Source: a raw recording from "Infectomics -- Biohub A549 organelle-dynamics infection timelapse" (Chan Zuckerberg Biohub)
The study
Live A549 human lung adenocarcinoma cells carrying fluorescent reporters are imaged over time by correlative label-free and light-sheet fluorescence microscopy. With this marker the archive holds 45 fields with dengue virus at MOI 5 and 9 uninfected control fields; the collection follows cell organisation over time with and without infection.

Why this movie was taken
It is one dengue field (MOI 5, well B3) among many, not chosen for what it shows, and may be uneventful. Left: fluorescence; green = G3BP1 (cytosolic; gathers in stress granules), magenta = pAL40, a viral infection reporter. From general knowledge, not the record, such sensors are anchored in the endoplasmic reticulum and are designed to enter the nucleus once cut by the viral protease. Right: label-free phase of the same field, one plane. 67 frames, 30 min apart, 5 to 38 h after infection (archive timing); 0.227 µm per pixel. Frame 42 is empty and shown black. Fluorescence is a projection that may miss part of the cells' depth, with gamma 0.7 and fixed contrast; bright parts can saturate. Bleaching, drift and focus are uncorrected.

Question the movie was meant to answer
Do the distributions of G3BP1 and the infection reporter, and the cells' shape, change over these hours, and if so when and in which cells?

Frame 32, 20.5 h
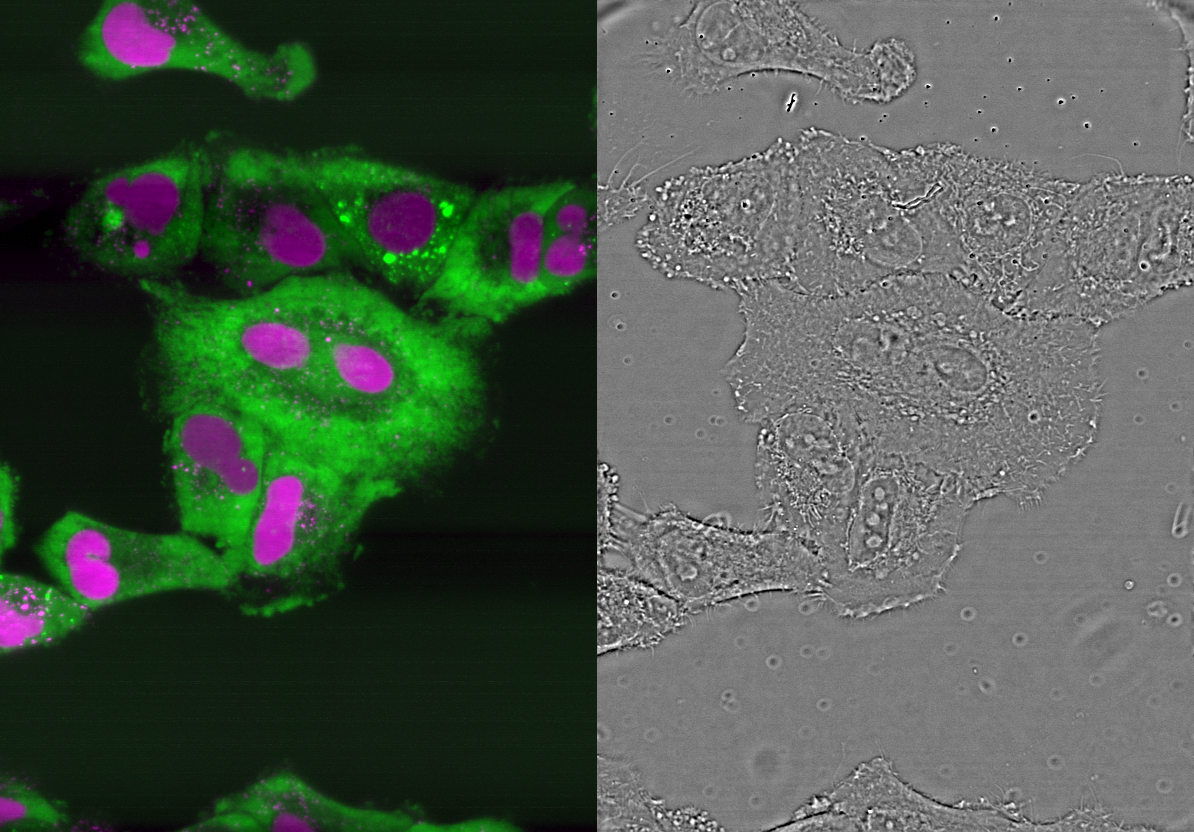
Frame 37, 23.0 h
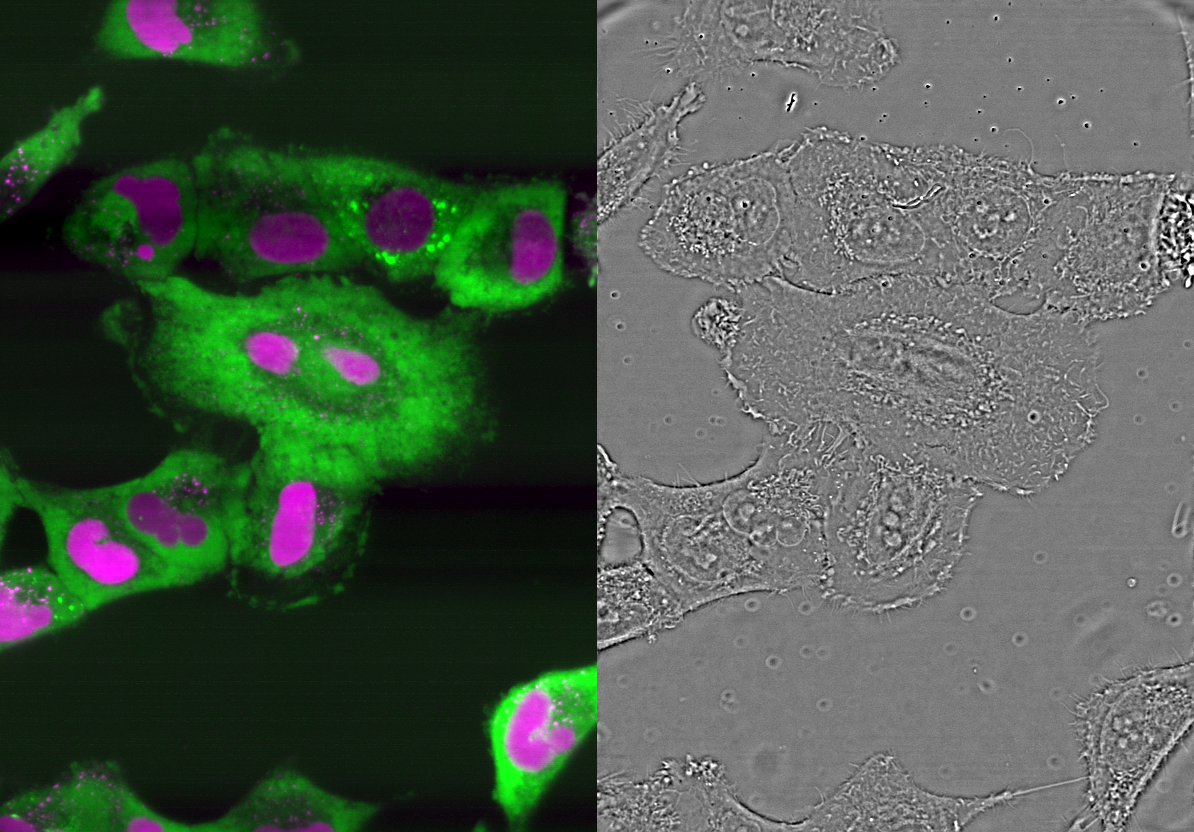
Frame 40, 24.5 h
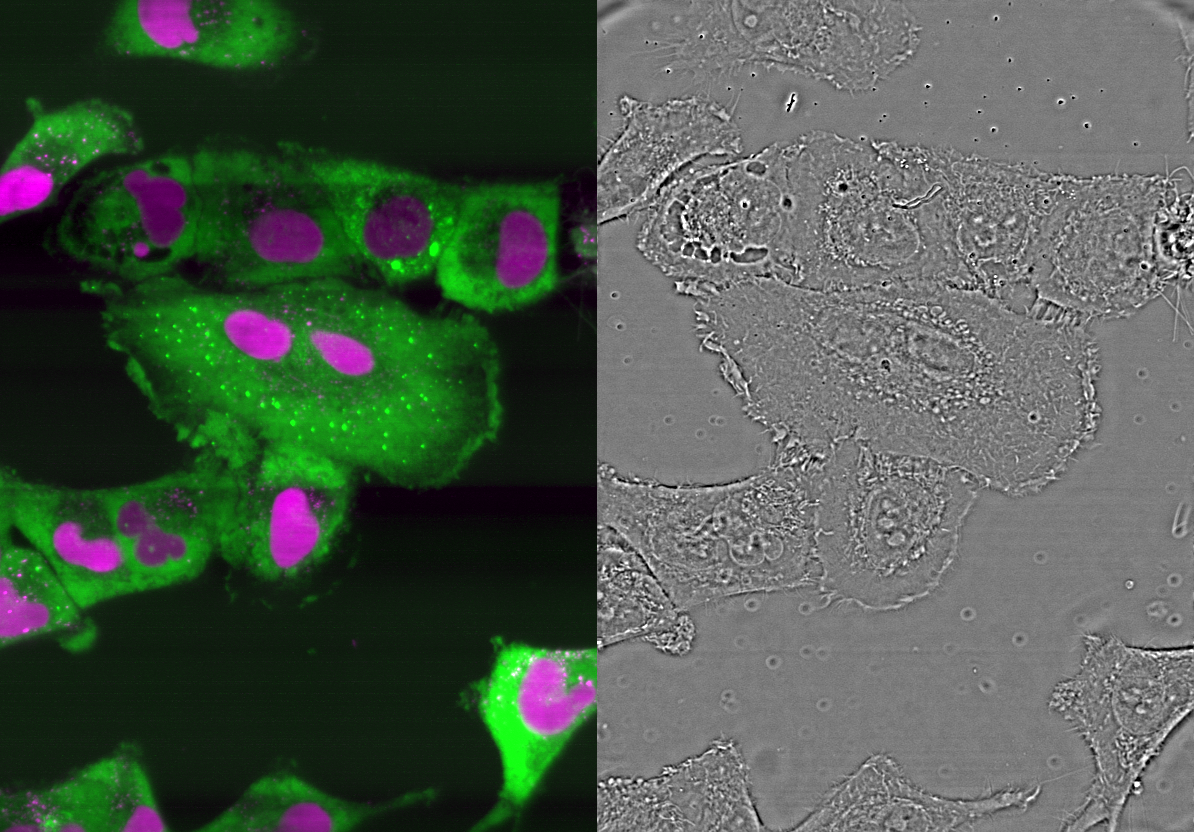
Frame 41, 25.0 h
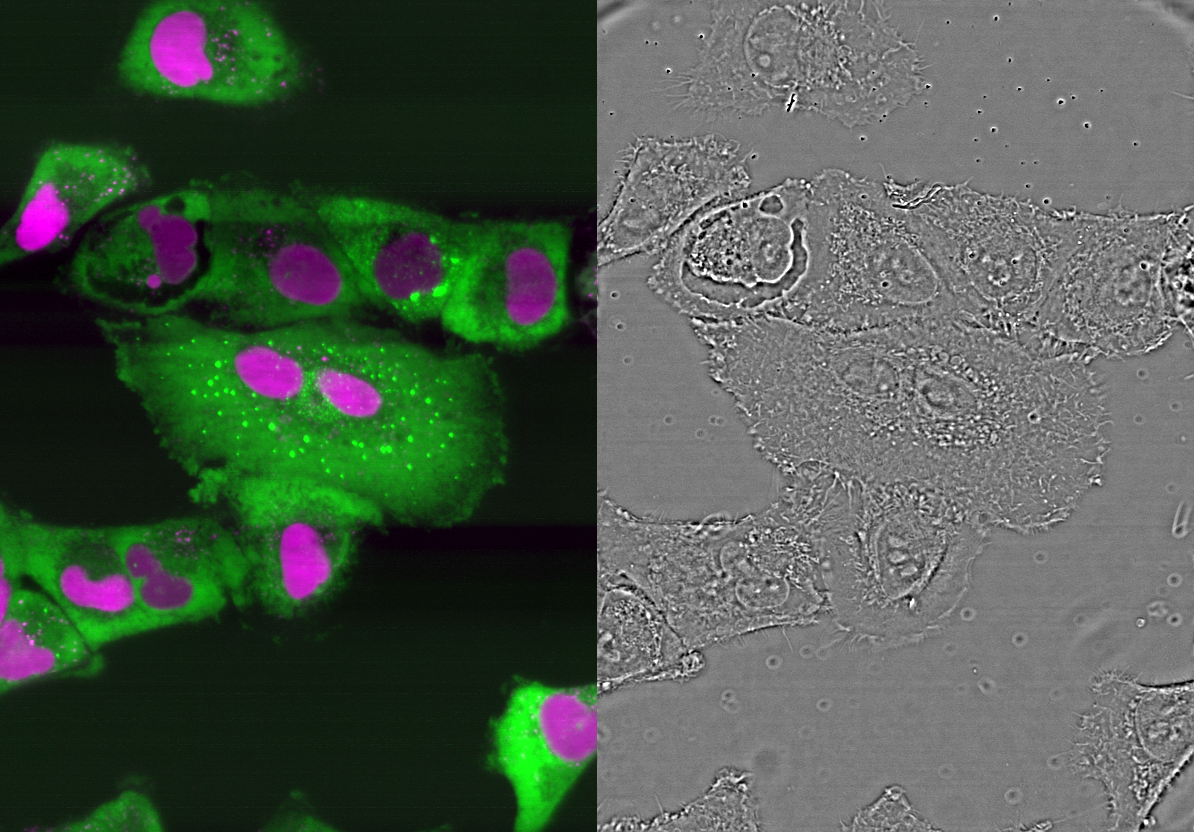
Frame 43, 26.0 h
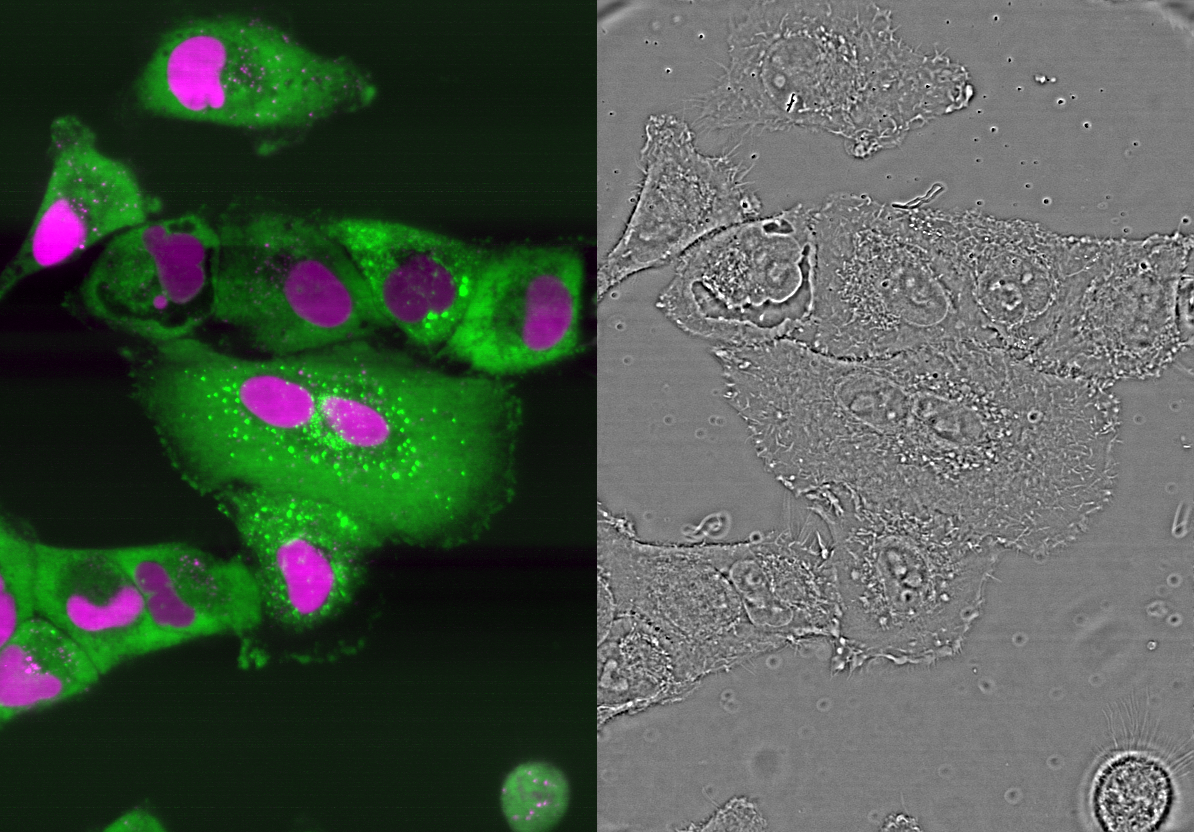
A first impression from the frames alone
Both nuclei shrink for about two hours, then refill as the granule burst begins. Seen: at 22.5 to 23.5 h both nuclei are small, one tapered, inside an oval zone of altered G3BP1 texture. By 24.5 h they are full again, the oval zone is gone, and dozens of granules dot the cytoplasm, all within one or two frames. Established: nuclear size follows the osmotic and mechanical balance with the cytoplasm. Inference: either a perinuclear compartment squeezed the nuclei and was released as polysomes disassembled, or the cell was thick around its nuclei and flattened, which would enlarge their projection. Two nuclei in one cytoplasm changing together point to a cytoplasmic cause.

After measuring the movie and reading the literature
Two nuclei look smaller, perhaps tilted, before granules
In one dengue-exposed cell both of its two nuclei looked smaller for a few hours and then widened as stress-granule-like dots appeared, but this is probably a change in how the nuclei lay in the imaged depth rather than true shrinkage, and three of the four other cells checked made such dots with no clear dip beforehand.

The test that would decide this, nuclear volume and height in the 3D stacks, could not be run; only a projection and one phase plane are available. The projection may miss part of the cell's depth and could by itself produce the apparent shrinkage.

One very spread cell with two nuclei, in a dengue-exposed field, holds the infection reporter in both. The first reader saw both nuclei shrink and refill as G3BP1 granules burst out. The fall in projected area is real in 2 of 2 nuclei of this 1 cell: left 124 to 77 µm², right 126 to 56 µm², moving together. Granules appear at 24.5 h. The decline takes four to five hours, not two; the left nucleus starts recovering one frame before granules, and the right is far from full at that point. The organelle ring round the nuclei persists; the G3BP1 texture changes.

The preferred reading is geometry: nuclei tilting or rising partly out of the imaged depth. The right nucleus loses reporter without brightening, and G3BP1 signal inside its footprint rises from 0.16 to about 0.6 of its surroundings. The blurred ends are the inner poles, and in phase its outline gives way to ridges at frames 36-39, then returns.

Several measurements go against this. Fill-in is seen in only 1 of 2 nuclei; the left peak rises by about 20%, as squeezing or shrinkage would give. The right nucleus' G3BP1 ratio rises again at the end with no comparable loss of area. The reporter sum is taken inside the outline, so it is partly tied to area. Tilt is therefore inference, at about 65%.

The link to granules is weak. Of 5 bursts checked individually, 1 has a dip over 30%, 1 (the lower neighbour) a mild one of about 14%, and 3 no clear dip. The left nucleus had the same small look at 12.5-15.5 h and enlarged without a burst. Only these 2 of 77 nucleus tracks in four infected movies passed a dip filter, which under-counts. In 11 automatic onsets the median area ratio was 1.08 against 1.02 at all times, a slight untested excess in the reader's direction. The one control opened showed nothing similar by eye but cannot be measured this way.

The record has no paper. The nearest paper opened, PMC10850064, shows nuclear volume following osmotic and mechanical state and warns about projections. What is left as new is an unproven timing in one cell.

Verdict: a real change in projected area in one cell; shrinkage is probably, not certainly, a projection effect, and no general coupling to granule onset is shown.

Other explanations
1. Squeezing by a perinuclear compartment or actin cables (about 18%). For: ridges over the right nucleus in phase, tapering, left peak up. Against: the right nucleus does not brighten. No actin marker, so untested; may combine with tilt.
2. True volume loss from osmotic or colloid balance, reversed as polysomes disassemble (about 10%). For: both nuclei change together, left peak rises, the lower cell has a mild dip near its own burst. Against: right nucleus loses signal and gains G3BP1; left recovers before granules; 3 of 5 bursts have no clear dip; the left dipped earlier alone. Volume and translation were not measured.
3. Whole-field focus, bleaching or display artefact (about 4%). Against: N1 and N2 stable, phase-field sharpness 9.4-11.2 over frames 28-49. There is no independent focus marker: the dark ring tried is fixed to the camera.
4. Reporter leak or segmentation error (about 3%). Against: G3BP1 and phase change in the right nucleus; two related segmentations agree. Weaker for the left.
Granule link: one cell with two non-independent nuclei; coincidence and a shared cause cannot be told apart.

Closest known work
Nearest opened: PMC10850064 (passages): nuclear and cytoplasmic volumes in single living cells; nuclear volume changes with hyperosmotic shock, detachment and spreading, and the authors warn about 2D projections and poor vertical resolution. Same: nuclear size follows osmotic and mechanical state. Differs: true volumes, no virus, no granules. Left as new: only an unproven timing of projected area with granules in one cell.
PMC10312499 (passages opened): polysome collapse and G3BP1 granule formation raise cytoplasmic particle mobility. The passages read do not report nuclear size change.
PMC10766649 (passages opened): Zika infection gathers cytoskeleton round the nucleus through SUN2. Fixed cells; passages read give no nuclear area or granules.
PMC5974301 (abstract only): loss of perinuclear actin cables raises nuclear height; no virus.
PMC9410708 (abstract only): colloid osmotic control of nuclear size in fission yeast; general form of the reader's mechanism.
PMC8857493, PMC6613768 (abstracts only): flaviviruses and stress granule disassembly or suppression; nuclear size not mentioned.

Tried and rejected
Dark ring in phase as a focus reference: rejected, fixed to the camera across the stage jump. First tracking merged the two nuclei at late and early frames; replaced by exclusive assignment (frames 9-10 of the left nucleus are mis-segmented and unused). Automatic onset detection gave 19 events, several with merged or lobed nuclei; only the 11 with smooth outlines were summarised, one of which (other4, frame 40) has an earlier unexplained area jump. The detector missed the large-cell bursts in other2 and other3 and N2's, measured instead at hand-chosen positions; the other3 track matched 40 px from the guess but is identified by its granule jump (6 to 30). Not run: depth, volume, dry mass, whole-cell height, nuclear outlines in controls. A search on nuclear size after translation block returned nothing on point.

